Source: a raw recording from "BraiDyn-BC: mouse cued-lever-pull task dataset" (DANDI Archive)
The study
An open collection pairing wide-field calcium imaging of the dorsal cortex with behavioural measurements while 25 water-restricted, head-fixed mice train over 15 sessions to pull a lever with the right forelimb within 1 s of a tone and hold it for water.

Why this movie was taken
One of many routine recordings, not chosen for its content. Awake female VGluT1-Cre::Ai162 mouse, 149 days old, training day 15 of 15. GCaMP6s in excitatory neurons, imaged through intact skull, reports population calcium, not single cells. Left panel: blue-excited fluorescence, fixed contrast. Right: blue minus violet dF/F against each pixel's 25th percentile in this clip, -6.5% (black) to +32.6% (white); some vessel signal may remain. Olfactory bulbs top, visual cortex bottom, left hemisphere left. Excerpt of 59.4 s, 199 frames, about 0.3 s each (9 raw frames averaged); spatial scale not recorded. Tones (0.2 s): missed at 3.8, 8.0, 12.7, 17.0, 21.4, 25.7, 30.3, 41.2 s; pull too short at 49.7 s; successful pull at 34.8, 57.8 s. Water: 35.6, 58.0 s. Other pulls: 45.5-45.8, 54.0-54.5 s. Licks occur throughout, longest bout 35.0-38.0 s.

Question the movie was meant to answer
How does activity across dorsal cortex relate over time to tones, lever pulls, licking, water and body movement in a trained mouse?

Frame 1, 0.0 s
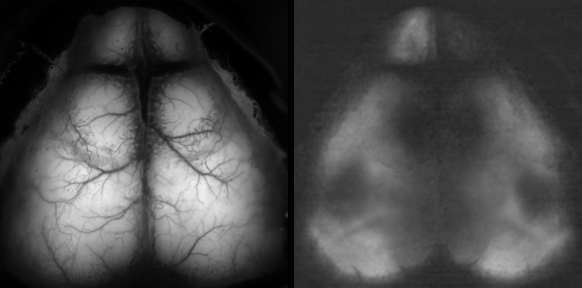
The dorsal cortex of this awake mouse is already active in a patterned, largely bilateral way, nearly 4 s before the first tone. Excitatory (VGluT1) neurons carry GCaMP6s, which brightens when calcium enters during spiking and synaptic input, so each region's signal sums many cell bodies and much neuropil. Olfactory bulbs lie in front; behind them come frontal motor areas, somatosensory cortex, midline retrosplenial cortex and visual cortex, linked by callosal, corticocortical and thalamic loops.

In other work, forelimb pulls engage the opposite motor and sensory cortex, here the left, while licking and whisking recruit both hemispheres widely. The test is how tones, pulls, licks and water shape this activity in a trained animal that will ignore most tones.

Now, visual cortex and anterolateral strips, probably including orofacial sensorimotor cortex, sit well above their low-activity reference on both sides. Medial frontal cortex and a lateral patch in each hemisphere, probably within the barrel field, stay near that reference, so this is not uniform arousal. Licking or facial movement could drive the anterolateral strips, but one frame cannot show it. The left olfactory bulb is far more active than the right, perhaps from uneven nasal airflow, although residual blood signal could contribute.

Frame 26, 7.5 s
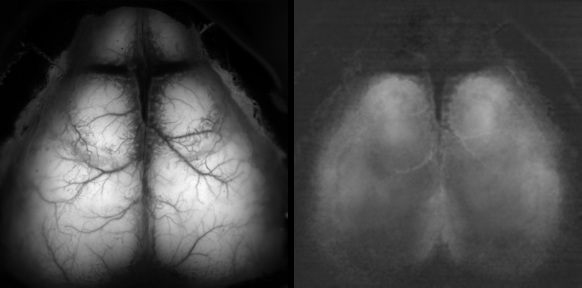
The cortex is switching between network states within about a second, and the broad states line up with licking rather than with lever pulls, of which there are none. At 2.4 and 5.1 s activity is mostly confined to the anterolateral strips, with weaker posterior signal. At 1.2, 3.6 and 7.5 s it is broad, including frontal and midline retrosplenial cortex, and is now strongest in both frontal motor areas. Licks are recorded at 1.1–1.4, 3.8–4.0 and 7.6–8.2 s, so tongue and jaw movement, with the arousal and body movement that accompany it, is the likeliest shared drive. Bright vessel outlines accompany some broad states, so part of that rise may be blood signal or brain motion.

At 6.3 s medial frontal cortex and the lateral patches, both low at the start, become active together in both hemispheres while the anterolateral strips and left olfactory bulb sit at or below reference. Reciprocally connected whisker motor and barrel cortex, perhaps engaged by whisking, could produce this pairing.

The broad state at 7.5 s precedes the 8.0 s tone, so that tone did not evoke it. The rise at 3.6 s begins around the 3.8 s tone and peaks at 4.2 s, after both tone and lick, so a tone contribution there cannot be excluded. By 5.1 s frontal cortex is quiet.

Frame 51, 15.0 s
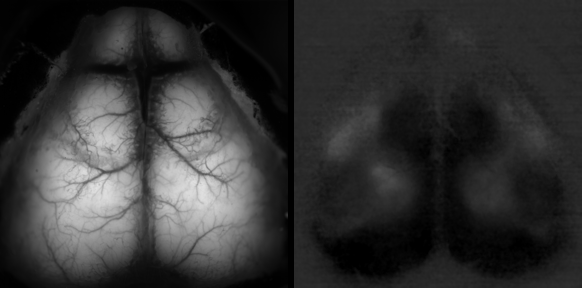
The cortex enters nearly the same bilateral state twice, each time with a lick bout that starts before the tone, and the mouse pulls after neither tone. Licks begin at 7.6 and 12.3 s, 0.4 s ahead of the 8.0 and 12.7 s tones. At 8.7 and 13.8 s medial parietal patches, probably trunk and hindlimb somatosensory cortex and adjoining association cortex, are among the most active areas. Anterolateral strips and the left olfactory bulb join them, while medial frontal cortex and the lateral patches stay comparatively low. Licking, with the sniffing and bracing that may go with it, explains this better than the tone. Right central cortex leads the first episode and the second is nearly even, so neither looks like a right-forelimb command.

The state is brief. By 9.9 s parietal activity has collapsed and the strips outlast it; by 11.4 s most cortex is quiet except faint medial frontal spots. Medial frontal cortex and the lateral patches then strengthen by 12.0 s, and activity is broad by 12.3 s as licking starts, before the tone. With tones 4–5 s apart, anticipatory licking is possible. The pattern at 0.0 s partly resembles this state although no lick was recorded then, so other movement may also recruit it. By 15.0 s frontal and visual cortex are low again.

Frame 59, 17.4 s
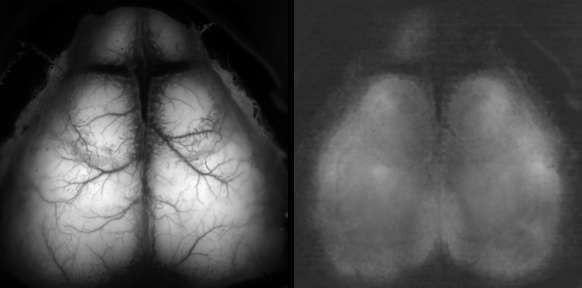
The cortex passes through a quiet interval and then activates almost everywhere just after another tone that the mouse answers with licking instead of a pull. At 15.3 s frontal and visual cortex are low, while a left parietal focus, probably limb or trunk somatosensory cortex, outlasts its right counterpart. Visual cortex recovers on both sides by 15.9 s as the anterolateral strips fall. At 16.2 s medial frontal cortex and the lateral patches rise together, as at 6.3 s. This repeat supports a coupled network, possibly whisker-related, that can engage without a tone; it fades by 16.5 s, and by 16.8 s most cortex is at its lowest.

The anterior frontal areas and retrosplenial cortex lead the rise at 17.1 s, after the 17.0 s tone and as licks begin at 17.2 s. By 17.4 s activity spans both hemispheres and the left olfactory bulb. Here, unlike at 7.5 and 12.3 s, nothing rises beforehand, so the tone may have set off licking or a startle-like movement; a purely sensory response cannot be separated from that movement. Blood signal or brain motion may add to the rise. The bilateral spread does not indicate a right-forelimb command.

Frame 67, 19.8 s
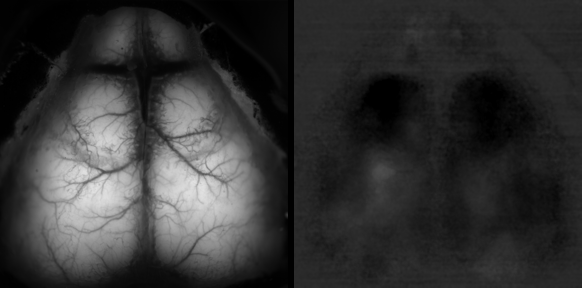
The cortex turns the broad activation into the strip-and-parietal pattern that also accompanied the two previous lick bouts, again without a pull. From 17.7 to 18.6 s, up to 1.6 s after the tone and spanning the end of licking at 17.9 s, the medial parietal patches, anterolateral strips and left olfactory bulb strengthen, while medial frontal cortex and the lateral patches lag. Licking preceded the last two tones and followed this one, so the sequence appears tied to licking, perhaps with sniffing and a postural adjustment, rather than to the tone itself. Right central cortex leads at first, and both hemispheres take part, so a right-forelimb command remains unlikely.

Shutdown is staggered. Frontal cortex is already weak at 18.9 s and lies below its reference by 19.5 s, when the left olfactory bulb is still active; the bulb fades by 19.8 s, leaving the small left parietal focus seen at 15.3 s. Excitatory firing has probably dropped sharply, through inhibition or loss of thalamic and arousal drive. Residual blood absorption could deepen the frontal trough, so it does not by itself prove active suppression.

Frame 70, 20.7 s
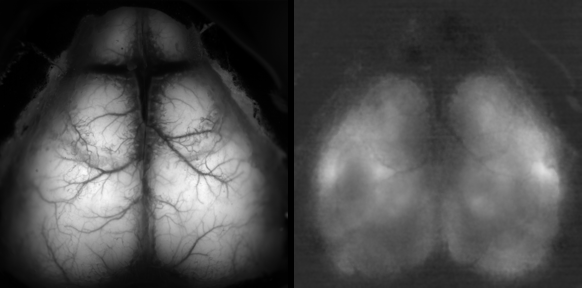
The cortex leaves its trough within about 0.3 s and builds a new bilateral activation around a lick bout at 20.4–20.8 s, before the next tone at 21.4 s. Neither a tone nor a pull begins it, so the licking, spontaneous or anticipatory, fits better than an evoked response.

Activity is patchy at first. At 20.1 s, just before the licks, paired medial frontal spots, retrosplenial cortex and the persistent left parietal focus lead. By 20.4 s it spreads through frontal and parietal cortex, and by 20.7 s the anterolateral strips dominate, with a particularly strong right lateral focus, while cortex beside the midline lags. This medial-to-lateral shift fits premotor activity followed by orofacial movement and its sensory feedback, and the strips' rise during the licks supports that reading without proving it.

The left olfactory bulb stays near its reference, so bulb and cortex can be recruited separately. The rapid frontal recovery also makes slow blood absorption a less likely main cause of the trough.

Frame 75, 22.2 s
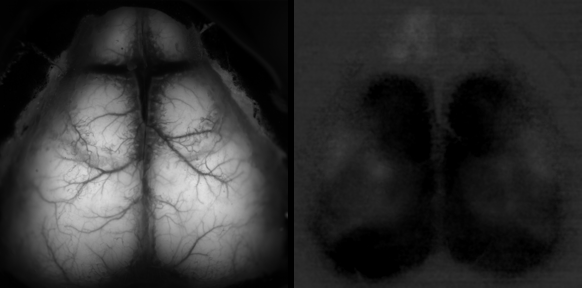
The cortex finishes its pre-tone activation and shuts down through the 21.4 s tone, again without a pull. Activity peaks at 21.0 s, just after the licks, led by the anterolateral strips, right lateral focus and medial parietal patches. By 21.3 s medial frontal cortex and the lateral patches are already weakening, so the pattern is largely in place before the tone. No lick follows this tone, and it produces no obvious further cortical rise by 22.2 s, which argues against an obligatory tone response.

The left olfactory bulb rises as cortex falls, stays active through 21.9 s and fades at 22.2 s, perhaps reflecting sniffing or uneven airflow. The strips and left parietal focus again outlast frontal cortex, suggesting that sensorimotor drive persists locally.

At 22.2 s frontal and visual cortex drop well below their reference, so the trough reaches farther back than at 19.5 s. Firing has probably fallen sharply, but increased blood absorption after the activation could deepen it.

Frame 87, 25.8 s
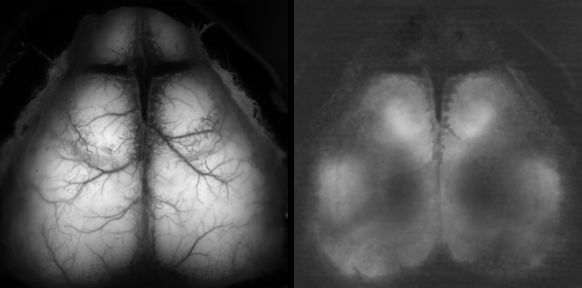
The cortex replaces the earlier strip-and-parietal pattern with its opposite, a bilateral medial frontal and lateral-patch network, building in three pulses while the mouse is still. Body movement averages only 0.3 of the session mean from 22 to 26 s. From the 22.8 s trough, midline and medial frontal cortex recover first, while the anterolateral strips fall far below reference by 23.4 s. Medial frontal and retrosplenial cortex peak at 23.7 s and fade by 24.3 s. The frontal areas and lateral patches rise at 24.6 s, with the left patch ahead, weaken by 25.2 s, then surge from 25.5 to 25.8 s, to about 20% above reference frontally. The medial parietal patches stay low throughout, and the left bulb stays low from 23.4 s.

This pairing resembles 6.3 and 16.2 s but recurs for about 3 s. Coupled whisker motor and barrel cortex remains a good guess: the patches lie where whisker maps place these areas (PMC5798595). The surge begins before the 25.7 s tone, so the tone did not start it; attention, whisking or preparation for the licks at 25.9 s could. The strips' partial recovery at 24.0 s and renewed fall by 25.2 s seem too fast for blood absorption alone, suggesting orofacial drive comes and goes.

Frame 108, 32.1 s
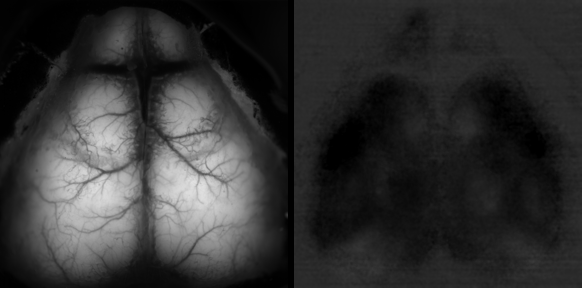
The cortex swaps its frontal and lateral-patch state for the strip-and-parietal one as the mouse licks after the 25.7 s tone, then meets the next tone with a brief frontal burst and no licks; the mouse pulls after neither. Licks run from 25.9 to 26.4 s. At 27.0 s the medial parietal patches and anterolateral strips are strongly active in both hemispheres, with the left olfactory bulb, while medial frontal cortex and the lateral patches lag. By 28.8 s most of this has collapsed. The right parietal patch now outlasts the left, so the earlier left focus was not a fixed asymmetry; uneven limb or trunk input is possible.

Paired medial frontal spots return by 29.7 s. Around the 30.3 s tone they jump to about 20% above reference in both hemispheres, the lateral patches join them, and activity spreads weakly across cortex at 30.6 s before fading by 31.2 s. The tone may boost a network that was already waking, but it also surges without one. With no lick, no strip-and-parietal state follows, although tones answered with licks lead into one, so that state probably depends on movement.

By 32.1 s most cortex is below reference, the strips deepest, suggesting reduced orofacial drive or low arousal, though residual blood absorption could contribute.

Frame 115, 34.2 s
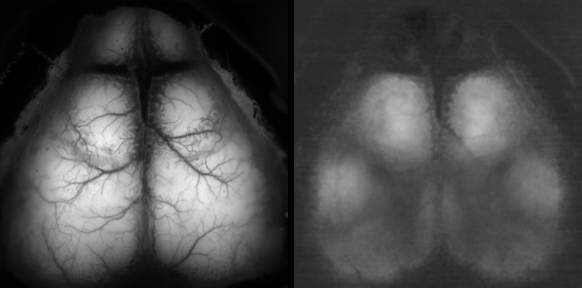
The cortex leaves its trough and rebuilds the medial frontal and lateral-patch network before the 34.8 s tone, the first in this clip that the mouse will answer successfully. Medial frontal cortex recovers first in both hemispheres by 32.4 s; the compact left parietal focus then returns by 32.7 s, so that asymmetry recurs, although it is not constant.

Both fade by 33.6 s, when visual cortex becomes the most active region and the anterolateral strips sink again. Frontal cortex and the lateral patches take over at 33.9 s and strengthen by 34.2 s, joined by retrosplenial cortex. Visual activity also preceded this pairing at 15.9–16.2 s, so a shared arousal or whisking drive may recruit these areas in sequence, with no light stimulus listed.

This state may help prepare action, but it also preceded the missed 25.7 s tone, so it does not predict success alone. Frontal activation is bilateral, not a left-sided forelimb command, and the left bulb stays low.

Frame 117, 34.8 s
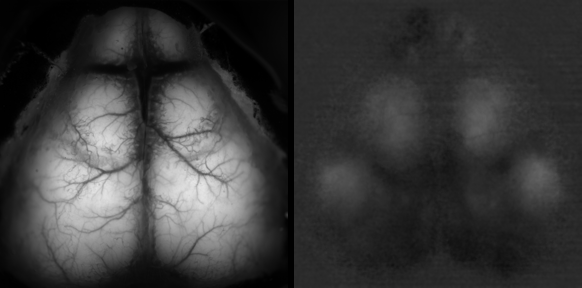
The cortex lets its frontal and lateral-patch network fade just as the 34.8 s tone arrives, so the tone the mouse will answer finds it in a declining state, not a peak. Medial frontal cortex loses about half its signal by 34.5 s and weakens further by 34.8 s, while retrosplenial and visual cortex sink to or below reference. Population firing has probably dropped sharply, though brain motion may exaggerate the first step, because sharp midline and vessel edges vanish with it.

The lateral patches hold on better, and the lead passes from left to right as the left one fades. If these are barrel cortex, whisker input may be shifting sides or outlasting premotor drive.

This weakens the idea that sustained frontal activity prepares the pull, although preparation could occur in deeper layers or unseen areas. Neither a tone response nor a left-sided forelimb command is evident yet; this frame falls too close to tone onset to exclude either.

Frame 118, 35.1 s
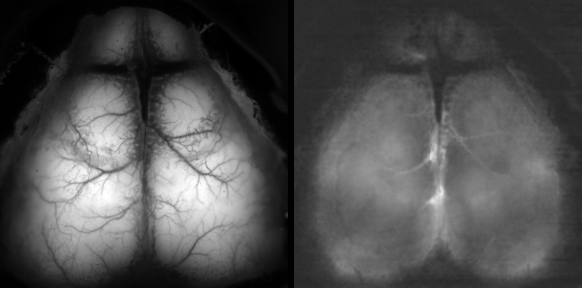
The cortex switches from a fading frontal and lateral-patch state to near-global activation within about 0.3 s of the tone, as the mouse starts a lick bout at 35.0 s and before its lever pull is recorded at 35.6 s. Excitatory populations rise in both hemispheres, including retrosplenial and posterior visual cortex that were at or below reference at 34.8 s, while medial frontal cortex no longer stands out. Shared arousal and orofacial movement drive, with sensory feedback, probably recruits so much cortex at once; the recorded pull cannot be the trigger because it comes later, although smaller limb movement could precede it.

Left central cortex, probably including limb sensorimotor areas, is more active than the right by about 6% of baseline. About half a second before a right-forelimb pull, this bias fits preparation or early movement of that limb. It is modest, and left-leading foci also occurred without pulls. The brightest midline and branching vessel signal is probably brain motion or blood, so retrosplenial firing may be overestimated.

Water comes only at 35.6 s, so it cannot cause this onset; tone and licking remain inseparable.

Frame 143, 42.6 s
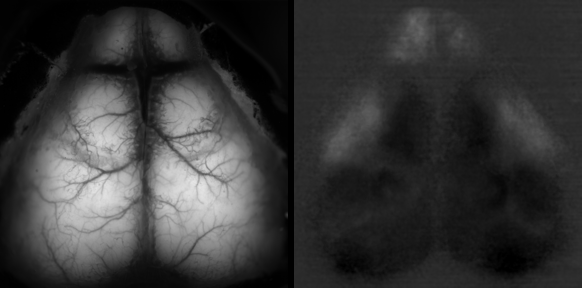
The cortex carries the lick onset through the pull and water into its broadest activation so far, dominated by the strip-and-parietal network, then shuts down in stages. Left central cortex keeps its lead over the right through the recorded pull at 35.6 s, which fits the right forelimb, and loses it by 36.3 s. At that time, 0.7 s after water and during licking, the anterolateral strips, parietal patches and left olfactory bulb are strongly active, while medial frontal cortex and the lateral patches lag, as in unrewarded episodes. Body movement reaches its maximum for the clip between 36 and 38 s, four times the session mean, so movement is enough to explain the strength; reward may add to it.

By 37.5 s most activity has dropped, but a compact right focus, probably limb somatosensory cortex, remains intense and is also visible in raw fluorescence. It is on the wrong side for the right forelimb, which pulls again at 36.2–36.4 and 37.6 s, so left-limb bracing or contact is plausible.

Parietal activity is nearly gone by 40.2 s, while the strips outlast the main lick bout. A modest broad rise accompanies fresh licks at 40.4–40.7 s, before the 41.2 s tone, which adds nothing visible. By 42.6 s posterior cortex is below reference, probably from reduced firing plus blood absorption, yet the strips and now both bulbs remain active.

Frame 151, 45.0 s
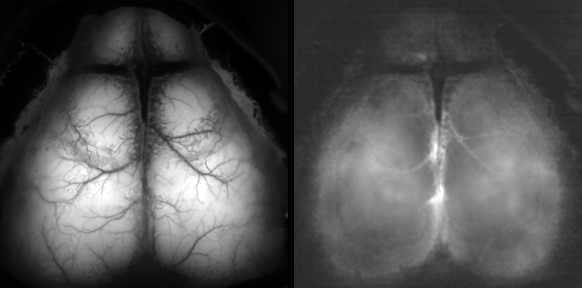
The cortex moves from a frontal-midline state into near-global activation with no tone nearby, this time as a lick bout begins at 44.5 s, about 1 s before the uncued pull at 45.5 s. The anterolateral strips and bulbs fade by 42.9 s. Medial frontal and retrosplenial cortex rise together by 43.5 s and peak at 43.8 s with faint lateral patches, while parietal cortex stays low. By 44.1 s this network has weakened and the strips have fallen far below reference, but medial frontal cortex revives at 44.4 s, just before the licks, so the dip is a flicker rather than a shutdown.

At 44.7 s both hemispheres are active, and central and parietal cortex strengthen further by 45.0 s, slightly more on the left. A tone is therefore unnecessary for this switch; licking, postural movement or pull preparation could drive it, as at 35.1 s, where licks also came before the pull. Bilateral spread favours orofacial and whole-body engagement over a pure right-forelimb command. Sharp vessels and edges outside the brain also appear, so the head or brain probably moved, making the midline signal unreliable. Similar frontal states came before several lick bouts without pulls, so this state does not specify a pull.

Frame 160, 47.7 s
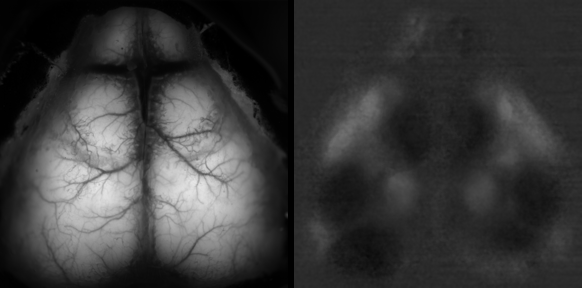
The cortex carries the uncued pull (45.5–45.8 s), made just after licking ends, into the strip-and-parietal state without tone or water, so strong recruitment needs neither, although the cortex-wide peak is about a quarter below the rewarded one at 36.0 s. At 45.6 s the most intense activity is a compact right central focus, probably forelimb somatosensory cortex, joined to parietal cortex behind it. This again lies on the wrong side for a right-forelimb pull. Bracing or contact by the left limb is plausible, but right central cortex led just as strongly at 8.7 and 18.0 s without a pull, so the bias is not specific to pulling.

Activity then moves back and evens out. The medial parietal patch strengthens on the left by 45.9 s and leads by 46.2 s as the right central focus fades, perhaps reflecting hindlimb or trunk feedback from a postural adjustment. The left bulb peaks around 46.2 s, after the pull, which could reflect sniffing.

Medial frontal cortex and the lateral patches decline early, while the anterolateral strips outlast the parietal patches through 47.7 s, probably through continuing orofacial drive. Left visual cortex is now below reference, likely from reduced firing plus residual blood absorption.

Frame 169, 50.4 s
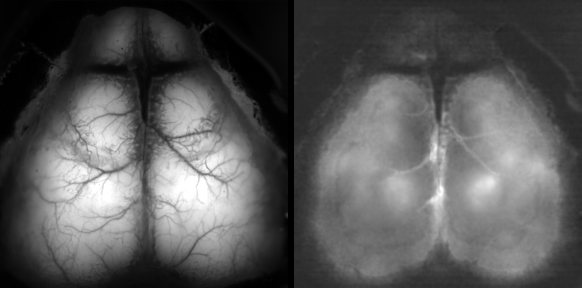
The cortex hands over from the strip-and-parietal state to the frontal and lateral-patch network, then activates almost everywhere after the 49.7 s tone, as the lever moves and licking starts at 49.9 s; the pull counts as too short. Posterior visual cortex recovers slightly by 48.0 s as the anterolateral strips fade, the third time it has preceded this network. Medial frontal cortex follows at 48.6 s, and by 49.2 s the lateral patches join it. The strips and parietal patches sink until 49.5 s, so the two networks again alternate, probably as orofacial and limb drive gives way to whisker or premotor drive.

The frontal state is still present, though moderate, when the tone arrives and spreads forward by 49.8 s. It had faded to a similar level at the 34.8 s tone, so its strength at tone onset does not separate the too-short pull from the successful one. Activation becomes general by 50.1 s, with tone, pull and licks inseparable.

By 50.4 s both hemispheres are active, with medial frontal cortex lagging. A right parietal focus is strongest, again on the wrong side for the pulling limb, fitting left-limb bracing at best. The left bulb barely rises. Brain motion probably exaggerates midline and vessel signal.

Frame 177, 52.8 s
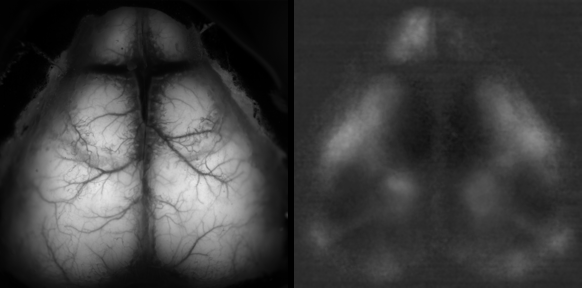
The cortex carries the failed pull into the strip-and-parietal state without water, then shuts down in stages as the lever is let go, a second case showing that strong recruitment does not need reward. The lever stays displaced until 51.5 s and licking lasts until 51.0 s. The vessel pattern mostly disappears by 50.7 s while the parietal patches keep growing, so they are probably neural rather than motion.

The right patch leads until 51.3 s, but the left overtakes it by 51.6 s, around lever release, as the left bulb strengthens. This right-to-left handover also came around the end of the 45.5 s pull, and could reflect left-limb bracing followed by trunk or hindlimb readjustment and sniffing. Meanwhile the lateral patches darken inside a rim of active cortex, so if they are barrel cortex, whisker drive is low or locally suppressed.

Between 51.9 and 52.5 s parietal activity falls by more than half. GCaMP6s decays slowly, so firing probably stopped abruptly once the limb effort ended. By 52.8 s the strips and left bulb persist with the compact left parietal focus, while medial frontal cortex has slipped just below reference, perhaps deepened by blood absorption.

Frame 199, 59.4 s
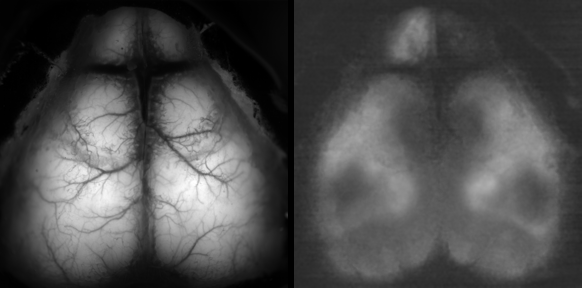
The cortex runs its movement-linked cycle twice more, once without reward and once with it. At 54.0 s, as the uncued pull begins, frontal and visual cortex lie below reference and only the left parietal focus stands out, so neither a frontal state nor broad activation is needed before a pull. Licks join at 54.1–54.5 s, and by 54.9 s the strip-and-parietal state is strong on both sides. A left central focus fits right-forelimb feedback, although right parietal cortex is equally active. The anterolateral strips and left bulb outlast the parietal patches at 56.1 s.

Medial frontal spots return from the trough by 57.3 s and strengthen with retrosplenial cortex at 57.9 s, around the 57.8 s tone. Pull, licks and water all begin at 58.0 s, and activation is near-global at 58.2 s, with vessel signal exaggerating the midline. By 59.4 s, with the lever still held and licking over since 58.7 s, it has become strip-and-parietal, right side leading, no stronger than the unrewarded state at 54.9 s.

Across the clip, cortical activity tracks recorded licking and body movement better than tone or water: every lick bout comes with a rise, and activity follows the load sensor closely. A right-forelimb command never clearly separates from this, and brief or deep signals could be missed.

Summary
The dorsal cortex of this trained mouse cycles between bilateral network states, probably through shared thalamic, callosal and arousal drive. In one, medial frontal cortex and the lateral patches (probably whisker motor and barrel cortex) rise together, at 6.3, 12.0, 16.2, 24.6–25.8, 30.3, 34.2 and 49.2 s, mostly while the body is fairly still. Near-global activation often follows as licking starts, as at 17.4, 35.1, 45.0 and 58.2 s, though brain motion and blood exaggerate the midline and vessels in the pull episodes. Activity next concentrates in the anterolateral strips, medial parietal patches and often the left olfactory bulb, while the first network lags (8.7, 13.8, 18.6, 27.0, 36.3, 46.2, 54.9 and 59.4 s).

Shutdown is staggered: frontal cortex usually fades early, while the strips, left bulb or a parietal focus can persist. Frontal cortex is below reference at 19.8 s, visual cortex at 22.2 s and the strips at 32.1 s. These troughs probably reflect reduced excitatory firing, deepened by residual blood absorption. The order varies, and cycles occur with or without tones, pulls or water.

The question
The movie answers this largely in favour of movement. All 13 recorded lick bouts come with a broad cortical rise, whether licks lead the tone (7.6, 12.3, 20.4 s), follow it (17.2, 35.0 s) or occur without one (44.5 s), and mean activity follows the load sensor closely (rank correlation 0.89 over 2 s bins). Other work likewise ascribes most widespread activity before a lick response to movement (PMC8285666). Tones have no fixed response: nothing rose after 21.4 or 41.2 s, and the 30.3 s tone, without licks, met only a brief frontal and lateral-patch burst. Pulls add little that is specific: in the first rewarded trial activation began with licking, about 0.5 s before the pull at 35.6 s, and unrewarded pulls (45.5, 49.9, 54.0 s) recruited similar states. The largest response (36.0 s) was rewarded but led into the strongest body movement, while the second reward gave no more than an unrewarded pull, so no distinct water response separates. A left central lead at 35.1–36.0 s fits a right-forelimb command but appears around only one pull. Licking, body movement and arousal cannot be told apart here.

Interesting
1. Medial frontal cortex and the lateral patches repeatedly alternate with the anterolateral strips and parietal patches (34.2 versus 59.4 s). The frontal state is favoured when movement is low and leads the strips in the 1.2 s before 9 of 13 lick bouts, with a similar lead in two other sessions of this mouse. It may reflect whisking, alertness or lick preparation held back while orofacial cortex is quiet. I am confident of the alternation, less of the identities. Whisker and face video, sensory mapping and regional silencing could test this.

2. The left olfactory bulb often activates while the right stays almost flat (0.0, 59.4 s). The day before, and ten sessions earlier, both bulbs of this mouse fluctuated about equally, and the right is not dimmer today. Fixed expression or optical differences are therefore unlikely, and a one-sided change in nasal airflow is plausible. I am confident of the asymmetry, moderately so of airflow. Recording respiration and occluding each nostril would help.

3. Right central cortex often leads, ipsilateral to the pulling limb (37.5, 45.6 s), but also without pulls (8.7, 18.0 s), and it leads again on day 5. It is therefore not a pull signal; left-limb bracing during general movement, or a habitual posture, could explain it. Confidence is low to moderate. Paw-force sensors, limb tracking and alignment across many pulls could test it.

